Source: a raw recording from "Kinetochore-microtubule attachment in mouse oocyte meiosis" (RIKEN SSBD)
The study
The authors ask how the stability of kinetochore-microtubule attachments is regulated during meiosis I in mouse oocytes, and test the roles of Aurora B/C kinases, kinetochore phosphorylation and the stretching of bivalents (paired homologous chromosomes).

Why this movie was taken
It is one of a set following kinetochores and chromosomes in live oocytes. AZD1152, an Aurora B/C inhibitor, was reportedly added 3 h after nuclear envelope breakdown. The frame of addition is not recorded, and the set may include untreated controls, although this file name contains "AZD". It is one of two recordings from the session, probably consecutive parts. Left: maximum projection of 17 confocal planes 1.5 µm apart; green, mEGFP-CENP-C (kinetochores); magenta, H2B-mCherry (chromosomes). Right: transmitted light, middle plane only. 150 frames, about 5.14 min apart, 0 to 766.5 min from the start of recording; meiotic stage at the start not recorded. Field 30 µm, 0.119 µm per pixel. Projection hides depth; microtubules are not labelled. Images are smoothed, with fixed contrast and uncorrected bleaching. One frame is black (missing). Whole-field jumps are probably re-centring. The record does not identify the large round body in transmitted light.

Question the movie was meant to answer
How do kinetochore positions and chromosome arrangement change over time in an oocyte from the Aurora B/C inhibitor experiment, and when?

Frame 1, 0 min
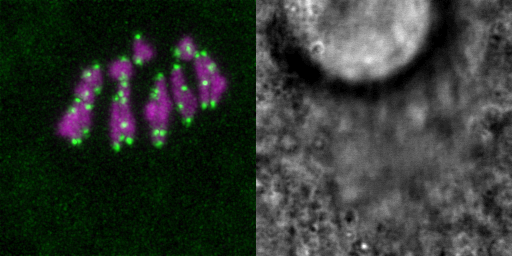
In a mouse oocyte in meiosis I, twenty bivalents, each a pair of homologues held together by crossovers, must attach to the spindle so that homologous kinetochores face opposite poles. In normal oocytes, Aurora B/C phosphorylates kinetochore proteins and loosens microtubule attachments, allowing wrong ones to be corrected. As bivalents are stretched and phosphorylation falls, attachments become more stable. AZD1152 tests what happens when this kinase activity is blocked, but whether the drug is already present here is unknown.

The chromosomes are already condensed and no nucleus encloses them, so the oocyte has passed nuclear envelope breakdown. They form several long, roughly parallel groups fanned over about 20 µm, not one compact plate. Because each larger group carries many CENP-C spots, it probably contains several overlapping bivalents. Kinetochores at opposite ends of some groups fit bivalents being pulled along a shared axis, but others lie partway along the chromatin, so full biorientation is not established. This suggests prometaphase or incomplete alignment, although projection could merge kinetochores at different depths.

The granule-poor cytoplasm beside the large round body may be the spindle region, since spindles usually exclude organelles; microtubules are not labelled to confirm this.

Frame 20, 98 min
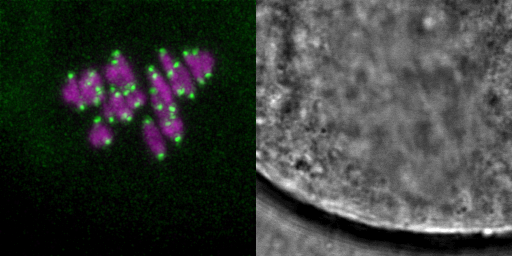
The bivalents are being pulled into line across the spindle, but they do not hold that position. The fanned groups reshuffle within the first half hour. One elongated bivalent, with CENP-C at both ends, then slides out toward the large round body: by 36-41 min its centre lies about 6 µm from the middle of the set, and by 46 min what is probably the same bivalent is within about 2 µm of it. Such a rapid return fits kinetochores tracking dynamic microtubules. By 67 min most bivalents form a band, with many kinetochores along its two opposite faces, as expected when homologues are pulled toward opposite poles. By 98 min the band is staggered again: several bivalents lie off it on the cortical side, at least one still with CENP-C at both ends. Some bivalents may therefore be bioriented but unequally pulled, though tilting could exaggerate the disorder in projection. Homologues have not separated, so this is not anaphase.

The chromosomes have also moved away from the large round body, while the cell edge has come within about 10 µm of the nearest ones. Re-centring alone cannot change these distances, so this is probably spindle migration toward the cortex, which actin drives in mouse oocytes; oocyte rotation or movement of the body could contribute. Faint striations parallel to the bivalents support the clear zone being the spindle. Neither behaviour reveals whether AZD1152 is present.

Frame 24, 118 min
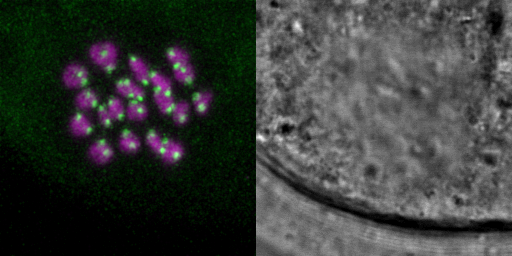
The bivalents are probably being turned so that we look more nearly along the spindle axis, rather than scattering. Between 98 and 118 min the long, overlapping groups resolve step by step into about 17-19 separate chromatin bodies. Many become short and round, with CENP-C spots over their middles instead of at opposite ends, as expected for bivalents viewed end-on. Others, mainly on the side that was already most elongated, stay oblique. The arrangement now looks like a tilted plate about 17 by 14 µm across. Either the spindle or the whole oocyte could have rotated; the altered cell-edge contrast does not decide between them.

Loss of stretching could also shorten bivalents, but would not by itself spread them apart so evenly. The count, near twenty rather than forty, argues that homologues remain joined. The staggering I attributed partly to unequal pulling at 98 min now looks more like the start of this tilt. Kinetochore separation along the spindle is mostly hidden in this view, so neither attachment stability nor an inhibitor effect can be judged.

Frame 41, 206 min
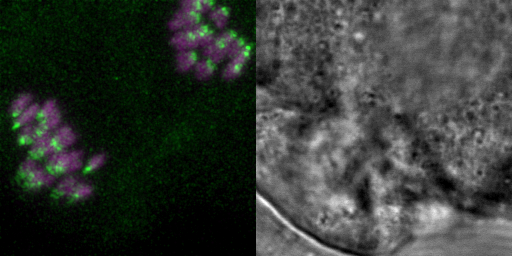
The oocyte enters anaphase I and homologous chromosomes separate. About 20 bodies resolve at 134 min, supporting the end-on reading of intact bivalents. The plate then turns side-on, and by 190 min many bivalents share one axis with CENP-C at opposite ends, as biorientation predicts. At 195 min the set is still whole; by 201 min two chromatin groups lie about 16 µm apart along that axis, and by 206 min at least 22 µm. Separation therefore began between 195 and 201 min, and its first step was faster than the roughly 1.3 µm/min that follows, if the frames are evenly spaced. In the group near the cortex, CENP-C leads and the arms trail, so its kinetochores are being pulled poleward. The other group, partly out of view, has less clear polarity. In other work, separase cleaves cohesin along the arms, while protected centromeric cohesin keeps sisters together.

One small chromosome trails on the inner side of the cortical group at 201 and 206 min, its kinetochore already facing the pole, so it is late rather than left midway. By 201 min clefts already flank the bulge around this group, so furrowing, probably polar body formation, accompanies separation closely. Largely orderly separation shows attachments could bear force, but cannot establish whether Aurora B/C was inhibited, and completed cytokinesis is not yet visible.

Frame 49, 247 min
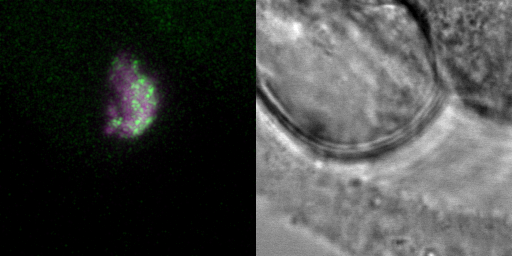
The oocyte pinches off its first polar body, and the chromosomes inside it gather into one mass. At 211 min the furrow has cut deeply beside a narrow neck. From 221 min a continuous boundary separates the clear, smooth polar body from the granular oocyte, though abscission cannot be confirmed. The remaining visible chromatin lies inside this polar body, so the movie no longer shows the chromosomes that probably stayed in the oocyte.

The trailing chromosome still stands out at 211 min but has joined its group by 216 min. At 221 min the set forms a curved band about 14 µm long just under the outer cortex, with CENP-C mainly on its cortical face. That face turns step by step toward one flank by 247 min, probably because the weakening spindle lets the mass rotate or because the polar body itself turns. One chromosome stands apart at 231 min, its CENP-C facing the rest, and rejoins by 242 min. It lies at the opposite end of the set from where the laggard merged, so it is probably a different chromosome. The mass is now about 10 µm long with individual arms blurred together, suggesting clustering, though changing tilt contributes.

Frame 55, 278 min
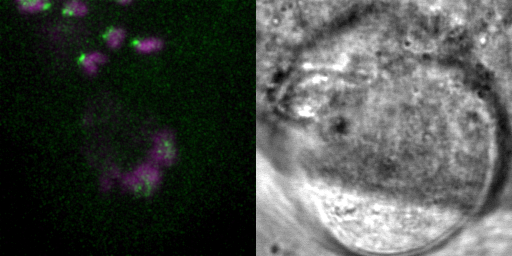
The oocyte's chromosomes come back into view as separate, condensed dyads, while the polar body set blurs, probably because it turns and moves out of the sharply imaged depth. From 247 to 273 min the polar body mass widens from about 6 to 8-9 µm, its brightest CENP-C signal falls by roughly 40% and H2B by about 20%, and its kinetochores become less distinct. By 278 min it is a patchy, curved band. Early decondensation or weakening spindle support could contribute, but rotation, defocus and bleaching can produce the same fading, so no change of chromatin state is established.

At 278 min, after an abrupt field shift, at least four separate chromosomes come into view about 14 µm or more away. Most carry CENP-C at one end only, as expected for dyads (sister chromatids joined at the centromere) with mouse telocentric centromeres. They are probably the oocyte's set, entering meiosis II without an interphase nucleus. They are not in one plate, fitting spindle reassembly or faulty alignment. Because they were out of view until now, when they scattered is unknown, and their arrangement cannot be ascribed to Aurora inhibition.

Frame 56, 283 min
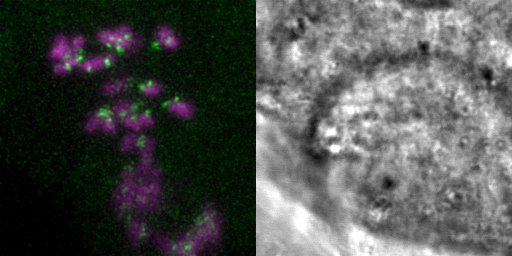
The oocyte's chromosomes had probably already scattered before this frame, because a field and probably focus shift reveals them rather than five minutes of movement. Two recognisable dyads keep a similar spacing with modest turning. The newly visible condensed bodies and clusters spread over about 17 by 12 µm, with no metaphase II plate.

In several upper chromosomes CENP-C faces the lower group, while some lower ones point theirs back, leaving many arms outward. Centromeres may therefore be drawn toward a shared region of a reassembling spindle, as in early prometaphase II. A few bodies carry CENP-C at both ends, which could be separated sister kinetochores or overlapping dyads.

Between these and the curved band, a hazy patch with weak CENP-C was barely visible at 278 min. It may be more of the polar body set, now nearer the imaged depth. Projection over the polar body boundary leaves ownership of the lower chromosomes uncertain, and an Aurora effect cannot be inferred.

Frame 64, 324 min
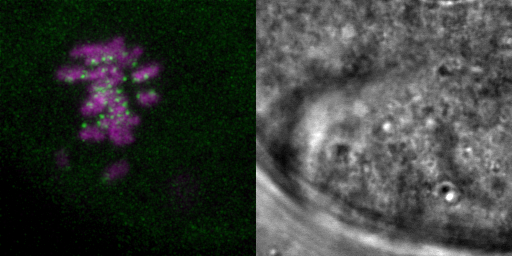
The oocyte's chromosomes are gathering and becoming ordered, probably as a meiosis II spindle captures their kinetochores. By 288 min the separate condensed bodies occupy one cluster, with a clear gap from the fainter polar body chromatin. This suggests that the middle chromosomes I could not assign at 283 min belonged mostly to the oocyte. From 298 to 309 min many arms run parallel, with CENP-C spots in rows between and along them, and the set lies over a granule-poor zone, probably the spindle. By 324 min the cluster is turned and more compact: most kinetochores crowd a central column, while several arms project outward on both sides. Biorientation of sister kinetochores could produce this, but tilt may also narrow the set, and there is no clear plate.

The polar body chromatin appears at 298 and 304 min as clusters several micrometres apart, rather than one mass, then largely leaves the imaged volume. No homologue or sister separation is visible, and this congression does not reveal whether Aurora B/C is inhibited.

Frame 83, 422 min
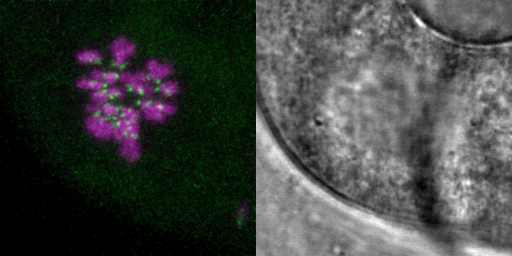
The oocyte's chromosomes probably form a metaphase II plate, which then turns toward us. From 324 to 370 min the chromatin narrows from about 12 to 8 µm while staying about 13 µm long. At 370 min most CENP-C spots lie within about 2 µm of the plate's midline, and the chromatin at its two ends turns its arms outward, as expected for an alignment with kinetochores in the middle. The spots do not form two separate rows, so sister kinetochores under opposite pull are not resolved.

From 391 min the set broadens again, and by 406 min it is a rosette, with kinetochores around a central gap and arms pointing outward. Mouse telocentric chromosomes look like this when a metaphase plate is seen along the spindle axis, so spindle or oocyte rotation explains the spreading better than scattering. Several chromosomes sit apart at the rim by 422 min, however, so some loosening of alignment remains possible.

The sisters have not parted into two groups, which fits the arrest at metaphase II known in unfertilised mouse eggs. The rosette alone does not show whether Aurora B/C is inhibited or attachments are correct.

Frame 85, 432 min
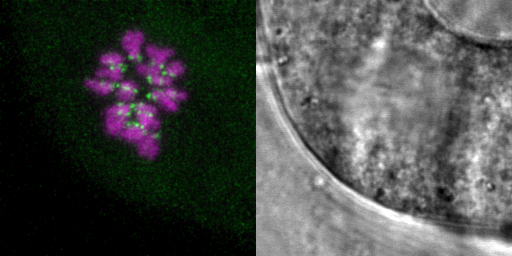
The oocyte's chromosomes keep shifting by micrometres within the rosette but stay one set, as expected when a spindle holds them by dynamic attachments. At 427 min a dyad on one flank stands apart, with two CENP-C spots about 1 µm apart on its chromatin, probably sister kinetochores still joined. By 432 min no chromosome on that flank is so isolated, so the rim loosening I raised at 422 min does not build into dispersal; tilt could also open and close such gaps.

The set remains about 15 by 12 µm. It now forms a compact ring, with kinetochores around its small gap, and a looser group with many arms outward. The set overlies a granule-poor zone bordered by granular cytoplasm, supporting a spindle beneath it, probably seen obliquely.

Sisters have not separated into two groups, so there is no anaphase II. The rounded, probably polar body chromatin seen at 427 min has left the imaged volume, and Aurora B/C activity cannot be inferred.

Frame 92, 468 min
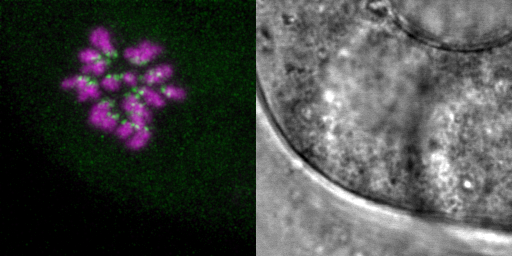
The oocyte's chromosomes stay together as one meiosis II set, but the rosette opens and rounds out. It widens from about 12 to 15 µm while remaining about 15 µm long, and by 442 min the compact ring has spread into separate bodies with CENP-C mostly inward and arms mostly outward. The set probably turned further face-on, but turning a flat plate cannot enlarge it. The plate was only about 13 µm long at 370 min, so some real radial loosening is likely, more than I allowed at 422 min.

The chromosomes continue to move individually: one dyad stands apart at 453 min, its CENP-C facing the set, and merges back into the outline by 463 min. Spindle forces on kinetochores and arms probably shift it, with the granule-poor zone persisting around the set. Roughly 17-20 bodies resolve, fitting twenty dyads with sisters still joined. Sister biorientation lies largely along our line of sight, so attachment errors and Aurora inhibition remain untestable here.

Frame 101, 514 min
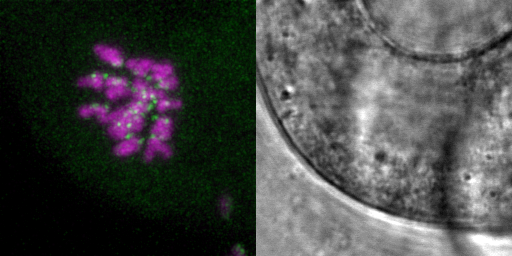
The oocyte's meiosis II chromosomes rearrange within their spindle but stay together, with no sister separation. From 473 to 494 min, many become elongated and roughly parallel, and several carry CENP-C spots spaced about 1 µm apart along that shared direction. This could be sister kinetochores under opposing pull as the spindle axis turns partly into view, though overlapping chromosomes could mimic it.

At 494 min two chromosomes stand off one flank with CENP-C toward the set. By 504 min they are closer, and by 514 min that flank has closed. The set narrows from about 15 to 12 µm, mostly after 494 min, with kinetochores crowded into a slanting central band and arms still projecting outward. The loosening I described at 468 min therefore did not progress to dispersal; congression and tilt probably both contribute.

Weakly labelled chromatin with CENP-C at 499 and 514 min, beyond a wide gap, is probably the polar body's, brought into view by rotation or re-centring, rather than lost oocyte chromosomes. Aurora inhibition remains untestable here.

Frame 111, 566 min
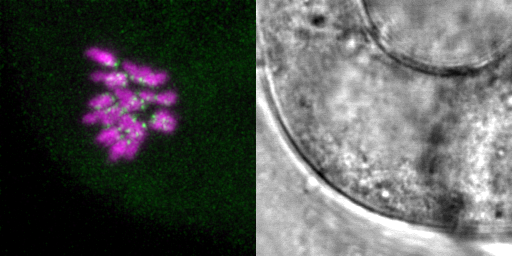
The oocyte keeps its meiosis II chromosomes condensed and together while they reorder within the spindle. The set packs closely by 525 min, opens gaps by 540 min, then forms parallel rows by 550-556 min, with CENP-C spots strung along and between them. At 566 min these rows are staggered: many arms point outward on both flanks from kinetochores nearer the middle, and one chromosome stands off one end, its CENP-C facing the set. Such reversible shifts probably reflect dynamic microtubule attachments and pushing on arms, together with changing tilt.

The set stays roughly 10-12 by 12-13 µm, so congression has not continued beyond 514 min into a tight plate; an oblique view or incomplete alignment could explain this. Sisters have not parted six hours after anaphase I, consistent with metaphase II arrest, which in other mouse oocytes depends on Emi2 restraining the APC/C. The granule-poor zone persists around the set, supporting a maintained spindle. Aurora inhibition remains untestable here.

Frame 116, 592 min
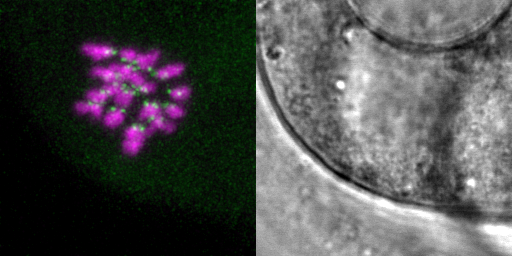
The oocyte's meiosis II chromosomes form a rosette again, probably because the spindle turns its axis back toward us. Between 566 and 576 min, the crowded bodies on one flank resolve into a curved file of about four chromosomes, each with CENP-C inward and arms outward, and a gap opens between them and the centre. The set widens from about 11 to 13-14 µm while its length stays near 13 µm, and changes little after 581 min. This favours an oblique view over incomplete alignment as the explanation for the staggered rows at 566 min, although some flank chromosomes may really have moved outward.

The chromosome standing off one end keeps its CENP-C facing the set throughout, so it is probably a tethered rim member rather than a lost one. Several CENP-C-bearing bodies still occupy the middle. The smooth, granule-poor zone beneath the set is now clearly bordered by granular cytoplasm, fitting a persistent spindle. Sisters have not separated into two groups, and sister biorientation is mostly hidden from this angle.

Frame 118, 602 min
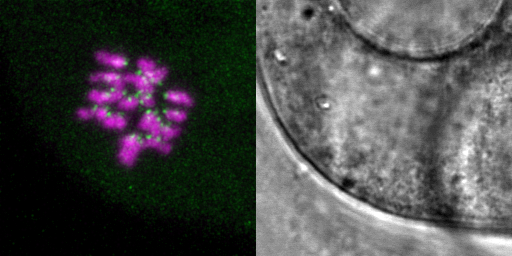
The oocyte's meiosis II chromosomes remain held as one rosette, which turns slightly in our plane while its members shift locally. The set stays about 14 by 13-14 µm, so neither congression nor dispersal has progressed. The curved file on one flank moves further than the opposite flank, while the opposite ends shift in opposite directions. This fits a rotation of roughly 10°, probably of the spindle or oocyte, since independent chromosome movements would be less coordinated.

Some movement is local: on the opposite flank, four chromosomes are now more evenly stacked and roughly parallel, arms outward and CENP-C mostly toward the middle, while gaps open between them and the rest. The chromosome standing off one end now lies beside the file's tip, with CENP-C spots spanning the junction, supporting its being a tethered rim member. The persistent granule-poor zone fits a maintained spindle. Sisters have not separated into two groups, so metaphase II arrest remains the likeliest state; Aurora inhibition cannot be judged.

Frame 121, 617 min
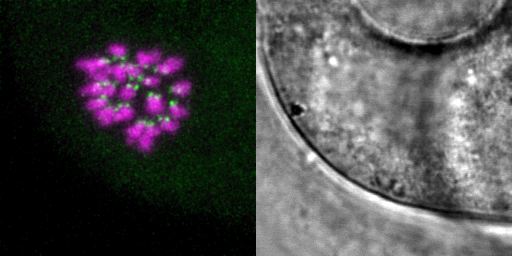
The oocyte's meiosis II chromosomes reverse their turn: as one rosette they rotate back in our plane by about 16° from 602 to 612 min and about 24° by 617 min, opposite to their smaller turn before 602 min, then open locally. Chromosomes on several sides of the set swing the same way around its centre and their arms turn with them, so the spindle is probably rocking to and fro, with its members following it loosely. The large round body and cell edge turn by no more than about 2°, which favours spindle movement inside the oocyte over rotation of the whole cell; cytoplasmic flow could drive it, but no flow marker is present.

The set narrows to about 12-13 µm, then returns to about 13.5 µm by 617 min. Gaps now isolate one dyad, with two CENP-C spots about 0.9 µm apart at its inner end. Similar pairs elsewhere are probably joined sister kinetochores, seen because the spindle axis is tilted, though overlap could mimic some. Sisters have not separated into two groups, which still fits metaphase II arrest; whether Aurora B/C is inhibited remains unclear.

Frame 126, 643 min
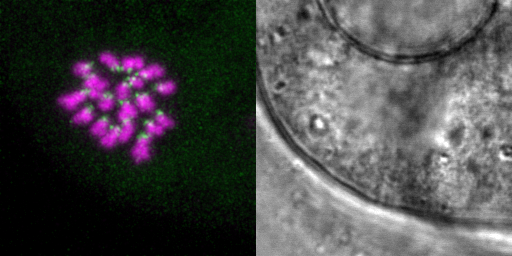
The oocyte's meiosis II chromosomes keep turning together, with local rearrangement, inside a spindle that still holds them as one set. From 617 to 643 min, rim chromosomes swing the same way around the set's centre, by about 25° on one flank but only about 10° on the opposite one. This fits spindle rotation combined with changing tilt or individual chromosome sliding.

By 628 min the dyad isolated at 617 min has neighbours beside it, and many arms align in parallel rows; by 643 min the rows have reopened into a rosette, with about 18-20 bodies. One rim chromosome stands out from 622 min, but its CENP-C stays toward the set and a neighbouring group, suggesting it remains tethered while its arms point outward.

The set stays about 13-14 µm across, so alignment neither tightens nor fails progressively. Sisters have not separated into two groups, fitting continued metaphase II arrest; Aurora B/C inhibition still cannot be judged.

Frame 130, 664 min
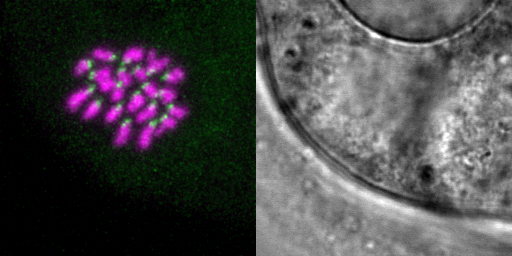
The oocyte's meiosis II chromosomes stay in one rosette but space out more evenly, and the coordinated turning largely subsides. From 643 to 664 min, chromosomes nearest the large round body slide along the rim and swing their arms by about 15-20°, while those on the side flanks barely move around the centre. Local sliding or tilt therefore explains this interval better than spindle rotation.

By 653 min two neighbours near the cortical rim have parted, and one settles beside the former outlier. Many chromosomes on that side lie parallel, arms toward the cell edge and CENP-C at the inner ends, probably tethered at their kinetochores while their arms are pushed outward.

One broad body resolves into two by 658 min, each with CENP-C. About twenty bodies are now visible, so these are probably two overlapping dyads, although early sister separation cannot be excluded. No sister groups move apart, fitting continued metaphase II arrest, and Aurora inhibition remains untestable.

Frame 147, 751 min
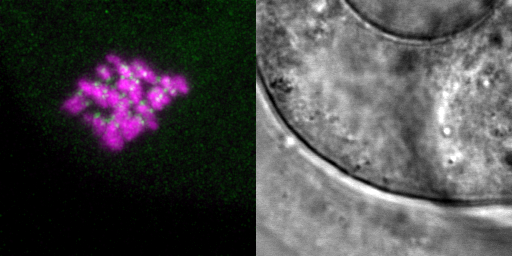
The oocyte's meiosis II chromosomes first turn as a unit, then crowd and overlap, probably because the plate tilts. Between 664 and 669 min the whole rosette rotates by about 20° in our plane with little change of internal order, while the cell edge and large round body turn by no more than about 2°; the spindle has therefore probably swung inside the oocyte. At 679 min, most rim kinetochores lie inward and arms radiate outward, as expected in a nearly face-on plate. About twenty bodies remain, weakening the early sister separation I left open at 664 min.

The crowding is fastest between 679 and 694 min, when the set shrinks from about 14 to 12 µm across and gaps close. It then widens to about 15 µm along one diagonal by 751 min, while bodies stay hard to separate. CENP-C remains discrete but is spread over the chromatin rather than mainly at the inner ends, as overlap of kinetochores at different depths in a tilted plate would produce. Real clustering or altered arm positions could contribute.

No sister groups separate, and the granule-poor zone persists, still fitting metaphase II arrest about nine hours after anaphase I. Aurora B/C inhibition remains untestable from this arrangement.

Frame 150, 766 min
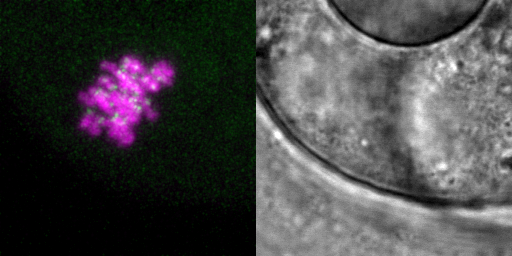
The oocyte's meiosis II chromosomes draw into a narrower set, with kinetochores crowded along its middle, probably because the plate tilts further toward side-on. The set narrows from about 15 to 11 µm across during the first 10 min, then holds, while its other dimension stays near 11 µm. By 761 min, arms project in roughly parallel tiers from one flank, and by 766 min most CENP-C spots lie along a central band between arms on both sides. The same order appeared at 324 and 514 min, so this is probably a recurring view of one dynamic plate; some real congression may contribute, since chromosomes at opposite corners draw inward. One group stays out on a flank but remains joined to the set.

The recording therefore ends with condensed chromosomes still in one set, over a granule-poor zone, more than nine hours after anaphase I. No sister groups have separated, fitting metaphase II arrest. Homologue separation and polar body formation succeeded, but without a control, drug timing or labelled microtubules, this cannot establish whether Aurora B/C was inhibited.

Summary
In mouse oocyte meiosis I, kinetochores attach bivalents to the spindle, and homologues separate when cohesin along their arms is cleaved. Aurora B/C normally destabilises wrong attachments. Here, condensed bivalents were fanned out at 0 min, mostly banded by 67 min and staggered at 98 min; one slid about 6 µm off the set at 36-41 min and was nearly back by 46 min. About twenty bodies resolved in a tilted plate by 134 min, and a shared axis appeared by 190 min. Homologues separated between 195 and 201 min, with furrowing already visible, and a continuous boundary enclosed the polar body from 221 min.

The oocyte's set, back in view from 278 min, was scattered dyads without a visible nucleus. It gathered by 324 min and probably formed a metaphase II plate around 370 min. Until 766 min it alternated between rosettes, with CENP-C inward and arms outward, and crowded or parallel-row arrangements. Changing spindle tilt and in-plane rotation probably explain much of this, with local chromosome movement and some real loosening near 468 min. Sisters never separated into two groups, consistent with metaphase II arrest.

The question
Partly. The movie shows clearly when arrangements changed: incomplete alignment (0-98 min), a probable turn toward end-on (98-134 min), CENP-C at opposite ends along a shared axis (190 min) and homologue separation (195-201 min). In anaphase, CENP-C led the arms in the cortical group. The scattered dyads (278-283 min) then gathered (288-324 min), and the set stayed together as a changing rosette (468, 602 min) or crowded set (766 min).

It does not show what Aurora B/C inhibition does. Drug presence and timing, microtubules and an identified control are missing, projection hides depth, and the oocyte's set was out of view for about an hour after anaphase. First-part recordings of other oocytes in the dataset begin before nuclear envelope breakdown and end roughly 2.3-2.8 h after it, with bivalents still unaligned. This second part therefore probably starts near the reported time of drug addition, but the gap between parts is not recorded. Successful division does not prove correct attachments: in other mouse oocytes, more than 20% of attachments at metaphase II were merotelic or lateral (PMC6680117).

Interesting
1. One small chromosome trailed in anaphase (201-211 min), its CENP-C already facing the pole, and joined its group by 216 min. It may have been slowed by an incorrect attachment or late arm release. The one standing apart in the polar body at 231-237 min lay at the other end of the set and is probably different. Trailing: fairly sure; cause: unsure. Labelled microtubules, faster 3D imaging and inhibitor-versus-control counts could test this.

2. Many scattered dyads pointed CENP-C toward a shared region (278-283 min), then gathered within about 40 min. A reassembling meiosis II spindle may capture kinetochores before it is fully bipolar. Moderately sure, since projection mixes depths. Tubulin and pole markers could be imaged from anaphase I onward.

3. The meiosis II set turned by about 24° between 602 and 617 min, reversing an earlier smaller turn, and by about 20° between 664 and 669 min, while the cell edge and large round body turned by no more than about 2°. The spindle may swing to and fro inside the arrested oocyte, although it is held close and parallel to the cortex in other work (PMC8448345). Fairly sure of the turn at 664-669 min, less sure of the earlier ones, where sliding and tilt contribute; cause unknown. 3D kinetochore and pole tracking with a flow marker could test it, with and without actin disruption.

